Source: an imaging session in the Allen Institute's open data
# While a picture stands still, inhibition in visual cortex changes hands

A mouse runs in front of a screen of motionless stripes. Nothing on the screen moves for ten seconds, yet the inhibitory neurons of its primary visual cortex do not settle. One set starts high when the stripes appear and fades. Another is pushed down and then climbs, doubling its signal if the wait is long enough. The stripes turn by a right angle, and both sets reset. This sawtooth repeats long after the mouse has stopped answering the task.

The same cells held a second surprise. Seconds after a change, more of them signalled where horizontal bars lay than whether the bars were horizontal or vertical. All measurements below come from one hour in one mouse. Published work is cited as such, and the proposed mechanisms are untested.

## The circuit and the experiment

Cortical inhibition comes from several families of neurons. Parvalbumin (PV) cells inhibit the cell bodies of excitatory neurons, and somatostatin (SST) cells inhibit their dendrites. Vasoactive intestinal peptide (VIP) cells mainly inhibit SST cells, which inhibit them in return. Layer 1 holds further types, including neurogliaform cells. Which family is active therefore matters as much as the total amount of inhibition.

In this six-month-old male, the calcium indicator jGCaMP8s was targeted to all inhibitory families, with nothing to tell them apart. Eight planes, each 400 µm square and 37 to 317 µm deep, were imaged about 9.5 times a second. They contained 829 cell bodies, spanning layer 1 and layers 2/3. Activity is given as the percentage rise in fluorescence over baseline (ΔF/F), and differences in it as "points". Shading in the figures is the standard error across trials.

The mouse was at the first stage of learning to detect visual change. In this protocol a static striped grating fills the screen and switches between vertical and horizontal, with no blank in between (Garrett et al., 2020, eLife). A lick within about a second of the switch earns water, and licking too early postpones the switch. There were 339 changes, typically 8 to 12 seconds apart. Of these, 23 came with a free drop, at the start or after ten misses in a row, and are not scored. Each orientation came in two versions half a turn apart, which should differ only in the position of the bars. Which orientation is called vertical follows the usual convention.

## An hour in two states

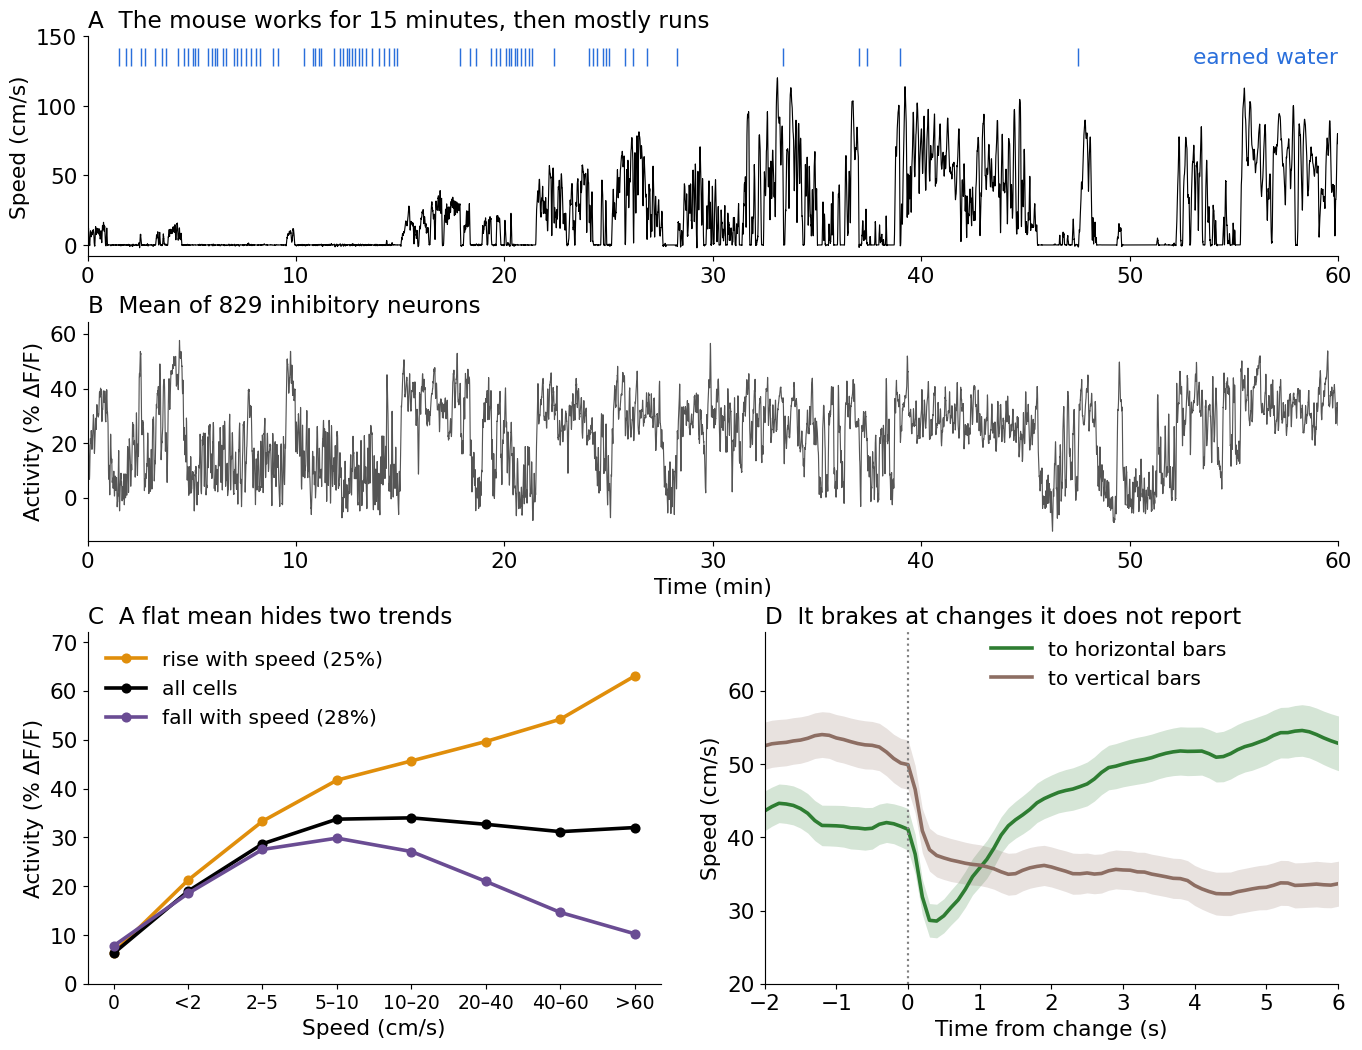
For 15 minutes the mouse mostly sat still and worked. It caught 50 of 56 changes (89%), with a median delay of 0.44 s. It also licked between changes, but that habit alone would have caught only about 29%. Then it took up running. It answered 26 of 85 changes in the next quarter hour and just 5 of 177 in the second half hour. By then it was probably sated, for it let 13 of 15 free drops pass without a prompt lick.

It still saw the changes. At those it ran through without licking in that half hour, it braked from 52 to 40 cm/s within about half a second. It slowed at 86% of these changes, against 45% of comparison moments. Unexpectedly, it also ran faster in front of horizontal bars than vertical ones, 51 against 38 cm/s, with the same direction of difference in 63 of 80 successive pairs. Vision kept steering the legs after it had stopped steering the tongue, so every apparent visual response had to be weighed against speed.

## 1. Movement recruits most interneurons, and speed redistributes their activity

Running raised the activity of 87% of the cells, and the population mean rose from 9% to 33% ΔF/F. Only 4% were suppressed, and most of those showed no fall until the glow of the surrounding axons and dendrites, the neuropil, was subtracted. Broad recruitment is the standard result: during visual stimulation, running activates VIP, SST and PV cells alike (Pakan et al., 2016, eLife).

The mean reached its ceiling at a walk. It was 34% at 5–10 cm/s and 32% above 60 cm/s. Beneath that plateau, 25% of cells kept rising with speed while 28% declined (panel C above). The declining cells peaked at 30% during walking and fell to 10% in a sprint, nearly their resting level. These trends held within two-minute stretches and in uncorrected fluorescence, and they repeated in separate parts of the session (correlation across cells, 0.92). Both trailed speed by half a second or more, which argues against mere movement of the brain. Cells that rose with speed were mostly deep. They made up 35% of cells below 180 µm and 6% of those in the top two planes.

The first step probably reflects arousal, which arrives with even slight movement. The later split could arise from acetylcholine, since inhibitory subtypes differ in whether their receptors for it excite or suppress them (Bugeon et al., 2022, Nature). It could also arise from the speed-driven cells inhibiting the others.

## 2. A change brings a brief burst and a longer lull

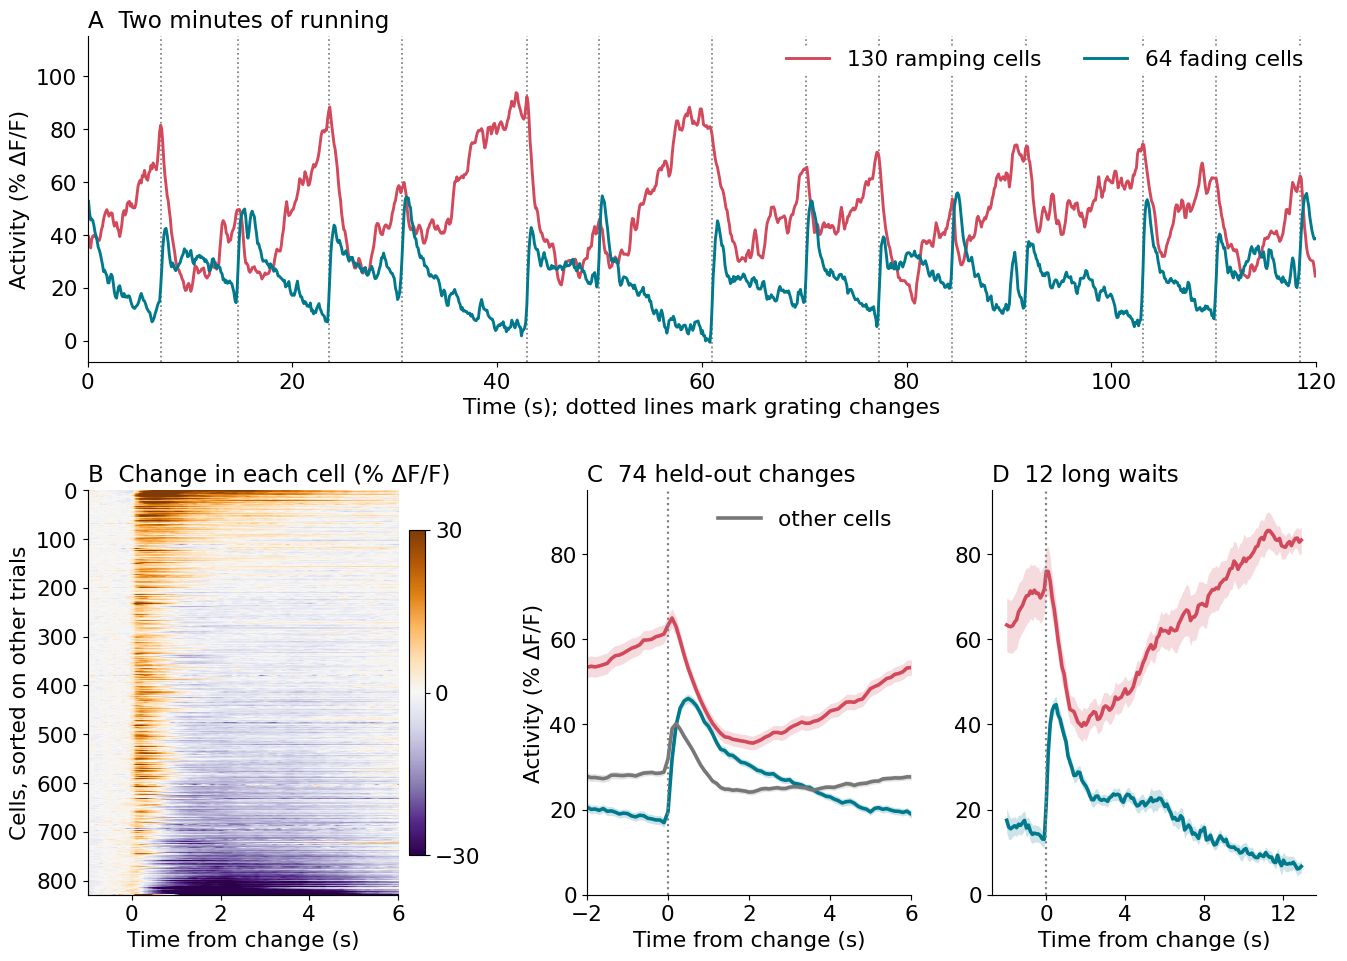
Across 154 changes met while running and not licking, 72% of cells gave a burst in the first 0.4 s. Typically under 5% passed the same test at moments without a change. The population rose within a tenth of a second, went from 34% to a peak of 45% at 0.2 s, and was back at its starting level before one second had passed. It then kept falling, to 27% at two seconds. Between 1.5 and 3 s, 58% of cells were below their earlier level and only 11% were above it. For most interneurons, the longer-lasting effect of a new picture was less activity.

The burst did not need braking. It averaged 9.6 points overall and 8.3 points on the 31 changes at which the mouse held its speed. Nor did it habituate over the last 45 minutes: it measured 8.6, 9.9 and 10.3 points in successive thirds of these trials, while licking died away. It did depend on state, reaching only about 5 points when a stationary mouse let the change pass.

The likely source is a volley of excitation from the thalamus and local excitatory cells, shared by most interneurons. The lull would follow as that drive adapts and the few interneurons that stay active suppress the rest.

## 3. Ramping cells and fading cells track the age of the picture

The slow responses formed a continuum, and each cell kept its place on it between separate sets of trials (correlation 0.92). The two ends deserve names. There were 130 "ramping" cells (16%), which fell by more than 15 points after a change, and 64 "fading" cells (8%), which stayed more than 5 points up.

On 74 changes not used to pick them, ramping cells gave almost no burst and dropped from 59% to 37%. Their mean fell on nine trials in ten. From a low point at two seconds they climbed steadily. In twelve waits that lasted over 13 s, they went from 42% to 83% and levelled off only at around 11 s. Fading cells did the reverse. They jumped from 18% to 40% in the first 0.4 s, and in the long waits they had sunk to 7% by the end.

The mouse sped up during those waits, from 40 to 63 cm/s, and nearly half of the ramping cells were among those that rose with speed. Yet speed does not explain the sawtooth. With speed and grating identity allowed for, ramping cells gained 4.0 points per second and fading cells lost 1.6. Ramping cells dropped by 24 points even when the mouse showed no net slowing, and they kept rising through 87 spontaneous slowdowns. Their loss of fluorescence was six times that of the surrounding neuropil. The drop occurred for all four gratings and stayed at 22 to 23 points from early trials to late ones. Running did, however, set its size. In a stationary mouse the ramping cells started at only about 10% and fell to baseline.

The two groups were spread differently in depth. Ramping cells were commonest at 77–118 µm, where they made up 23% of cells against 13% elsewhere. Fading cells made up 19% at 317 µm, 10% in the top two planes and only 4% at 118–238 µm.

Ramping cells behave much as VIP cells do in other studies. VIP cells are suppressed by high-contrast gratings, with contrast tuning complementary to that of SST cells (Millman et al., 2020, eLife). In trained mice they ramp up between familiar images and fall when one appears (Garrett et al., 2020). During ten seconds of a drifting grating, VIP and PV cells tend to grow more active while most SST cells decline (Heintz et al., 2022, Nature Communications). That last result is a warning that ramping alone does not identify a VIP cell. What this session adds is a ramp lasting some ten seconds, at the first stage of training, with an unchanging picture in view.

A reasonable guess is that the deeper fading cells include SST cells, which are rare in layer 1, and that these hold down VIP cells and gradually release them as visual drive adapts. The support is thin. In the 20 s after the gratings ended, when the screen presumably went blank, ramping cells rose to 100% and fading cells fell to 5%, a little beyond where the longest waits left them. A similar spell before the task also quietened the fading cells, but gave no clear rise in the ramping cells. The groups fluctuated in opposition around their average time courses (correlations of −0.2 to −0.5). However, this opposition vanished when the shared neuropil signal was left in, so it is weak evidence for a direct connection.

The ramp might instead express expectation of the next change. Its persistence in a mouse that no longer answered favours adaptation, without settling the matter.

## 4. The cells keep signalling where the bars are

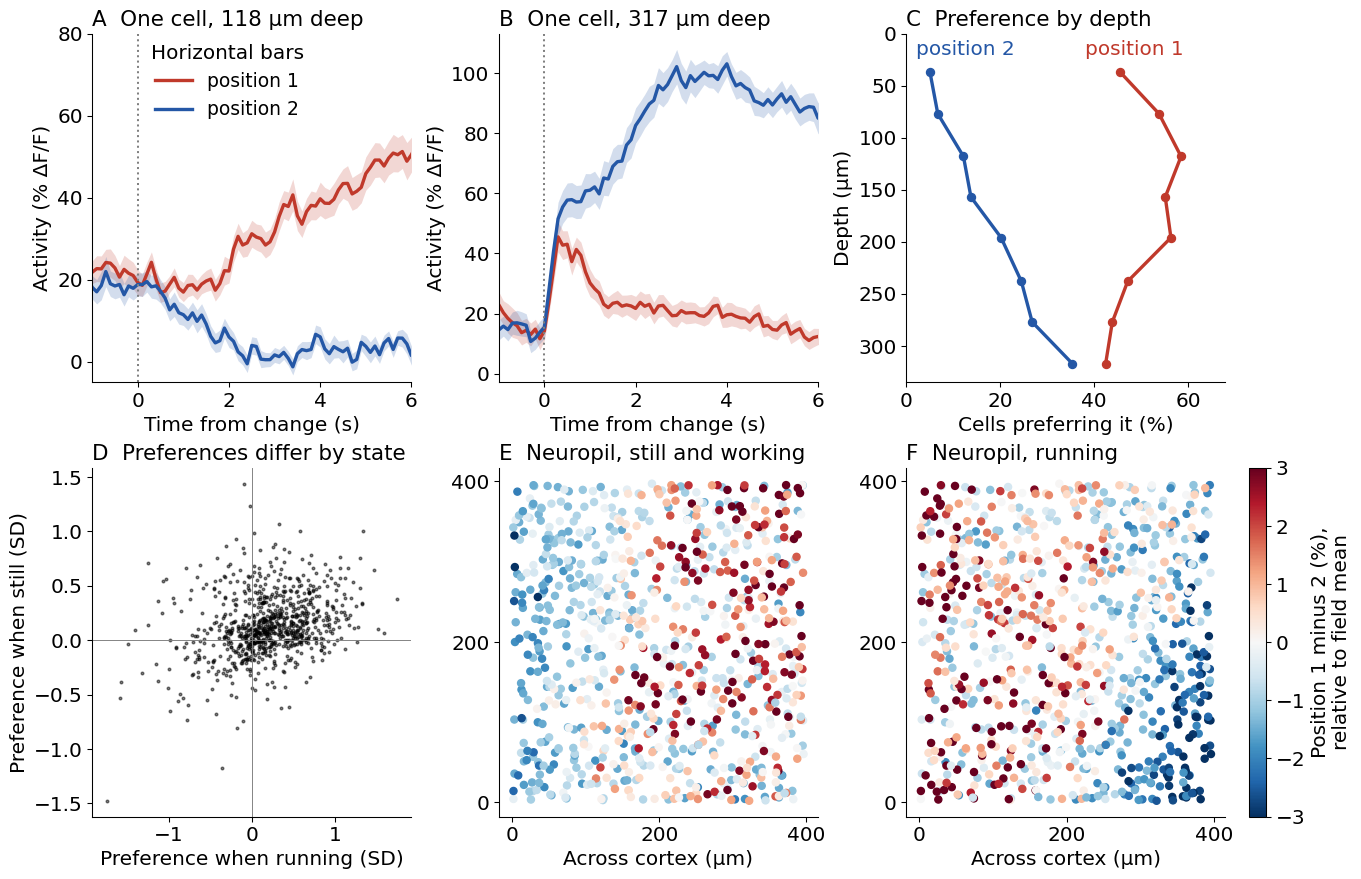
Interneurons are usually described as broadly tuned, because they pool many excitatory neighbours. One might expect them to treat two versions of the same horizontal grating alike. Yet 2 to 5 s after a change, during running, 69% of cells distinguished the two, with speed and time in the session allowed for. Shuffled labels gave under 1%. By comparison, 48% distinguished horizontal from vertical, and only about 30% distinguished the two vertical versions. Among cells that told the horizontal versions apart, the median difference was about 15 points, larger than the average burst.

The position signal was there from the start. In the first 0.4 s only 6% of cells individually distinguished the horizontal versions in their fluorescence. Their small differences were already enough, taken together, to identify the version on nearly every held-out trial, and that remained true at six seconds. The differences in fluorescence grew over several seconds, but some or all of that growth may be calcium accumulating. Depending on how slowly calcium clears, the difference in firing during the burst was between a quarter of its later size and full size.

Preferences were lopsided and layered. Half of all cells preferred one position and 19% the other. The minority grew steadily with depth, from 5% of cells at 37 µm to 35% at 317 µm. Opposite preferences in the same tissue argue against stray light from the screen. The effect also survived in 55% of cells after each cell's own neuropil was allowed for.

The probable explanation is geometric. A patch of cortex 400 µm wide views a small part of the screen, and with broad bars its cells may share much the same bright bar, dark bar or edge. Pooling over neighbours would average away orientation preference but preserve this common input. In keeping with that, the neuropil's preference varied smoothly across the field (panel F), and nearby cells were slightly more alike than distant ones. Some of the apparent orientation tuning may therefore be tuning for local light and dark. The deep minority could be cells driven by one bar position that suppress the majority, though that is a guess.

## 5. Those preferences shift with the mouse's state

The stationary mouse's interneurons also distinguished the horizontal versions, again well enough to identify nearly every held-out trial. But they did so with a largely different pattern. Across cells, preferences correlated at 0.92 between separate sets of running trials and 0.77 between sets of stationary trials, but at only 0.26 between the two states. Orientation preferences behaved similarly, with correlations of 0.86, 0.69 and 0.20.

Engagement or time in the hour mattered as well as running. The running pattern was unrelated to that of the early working spell (0.02) but partly matched that of late stillness (0.46). The neuropil's gradient across the field ran in the opposite direction during the early spell (panels E and F) and was nearly flat in late stillness.

Slow drift is not a sufficient explanation. In the second half hour, when running and rest alternated, their patterns correlated at only 0.3 to 0.4, against 0.63 within rest and 0.89 within running. The imaging planes also ended within 1.5 µm of their starting depth. Nor was the change complete. Once each cell's overall difference between the states was removed, a readout trained on running trials identified orientation on 97% of stationary trials and horizontal bar position on 80%. For vertical bar position it managed about 60%, close to chance.

The simplest mechanism lies outside the cortex. If the eye rests at different angles during work, rest and running, the bars fall on different receptive fields, and the map slides across the tissue. No eye or pupil measurements were available to test this. Running also brings many weakly active cells into play, which could alter the pattern too. The result should not be read as evidence that the circuit rewires its tuning.

## 6. Fruitless licks come with longer waves than rewarded ones

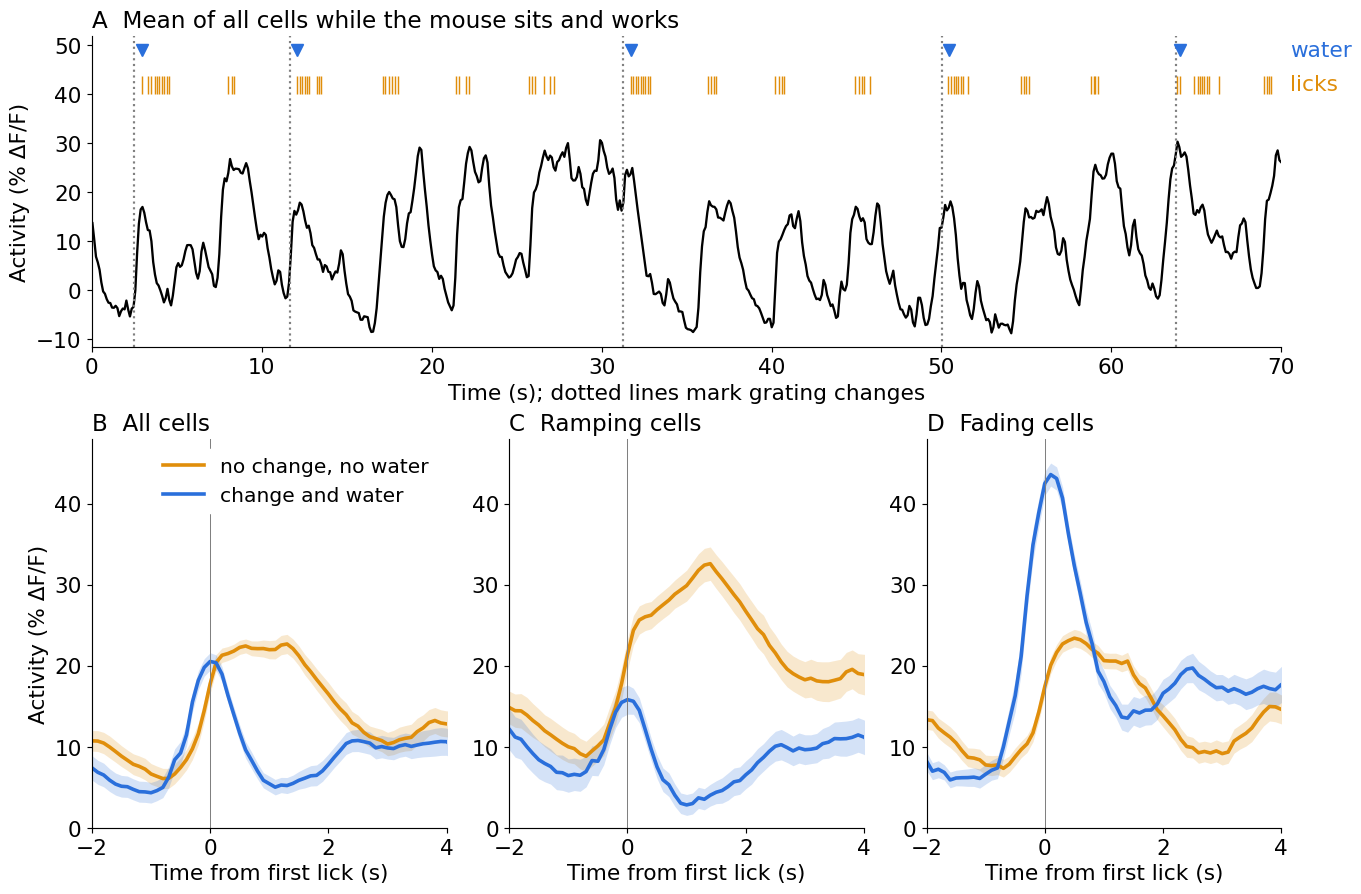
While the mouse sat and worked, it began a bout of licking about every five seconds, often with no change on the screen. Across 79 such unprompted bouts, 92% of cells became more active, at all depths. The population rose by 14 points, as much as in any average visual burst here. The rise began about half a second before the tongue first touched the spout and lasted roughly two seconds.

The 48 rewarded bouts in the same period reached a similar peak, visual burst included, but the wave collapsed within a second. Ramping cells, identified from running trials alone, showed the contrast most sharply. One to two seconds after an unprompted lick they were up by 20 points. After a rewarded lick they were down by 3, although the mouse licked more in that second (3.2 licks against 0.7). Fading cells responded about twice as strongly around rewarded licks as around unprompted ones. The division of labour seen during running thus reappeared during the task.

The wave evidently does not count licks. More probably it reflects a surge of arousal or body movement that accompanies the decision to lick, which a new grating cuts short by suppressing the ramping cells. Fidgeting contributes: among bouts with almost no wheel movement, the contrast shrank to +8 against −2 points. The suppression does not need water, since 43 changes that the stationary mouse let pass lowered ramping cells by 10 points. Water never came without a change, so its own effect is unknown. The result sits awkwardly with the VIP label, since reward activates many VIP cells across the cortex (Szadai et al., 2022, eLife). Either visual suppression outweighs reward in this task, or many ramping cells belong to another family.

## 7. The population fluctuates together at rest and comes apart in running

Between changes, fluctuations lasting one to several seconds were widely shared in the working, stationary mouse. The average pair of cells correlated at 0.29, where time-shifted traces gave zero. Distance hardly mattered. Pairs within 75 µm of each other across the cortex correlated at 0.30, and pairs more than 300 µm apart at 0.29. A single common pattern accounted for 33% of the variance.

Licking was not required. During later spells of complete rest, the correlation was still about 0.25, and irregular waves came every three to four seconds. During running, it fell to 0.07 and the common pattern accounted for only 10%, even though the cells were far more active. Heavier neuropil subtraction lowered all these correlations but preserved the fourfold contrast.

This fits the known shift from synchronized cortical activity at rest to desynchronized activity during arousal (Bugeon et al., 2022). At rest, a fluctuating common drive probably lifts and drops nearly all interneurons together. During running, that drive may stay high and steady, leaving each cell's own inputs to shape its activity.

## What this adds up to

In this mouse, behavioural state set the overall level of inhibitory activity, and the picture helped decide which cells supplied it. At rest, common waves swept the population. During running, it spread out according to speed, bar position and time since the last change. The opposing responses to speed cancelled in the average. Those to time did not: climbing cells far outnumbered fading ones, and the mean rose from 27% to 37% over the long waits. If the ramping and fading cells prove to be VIP and SST cells, each new picture would bring a few seconds of dendritic inhibition, followed by a gradual release as the picture grows old. Testing that requires the molecular identity of these cells and a record of their excitatory neighbours.

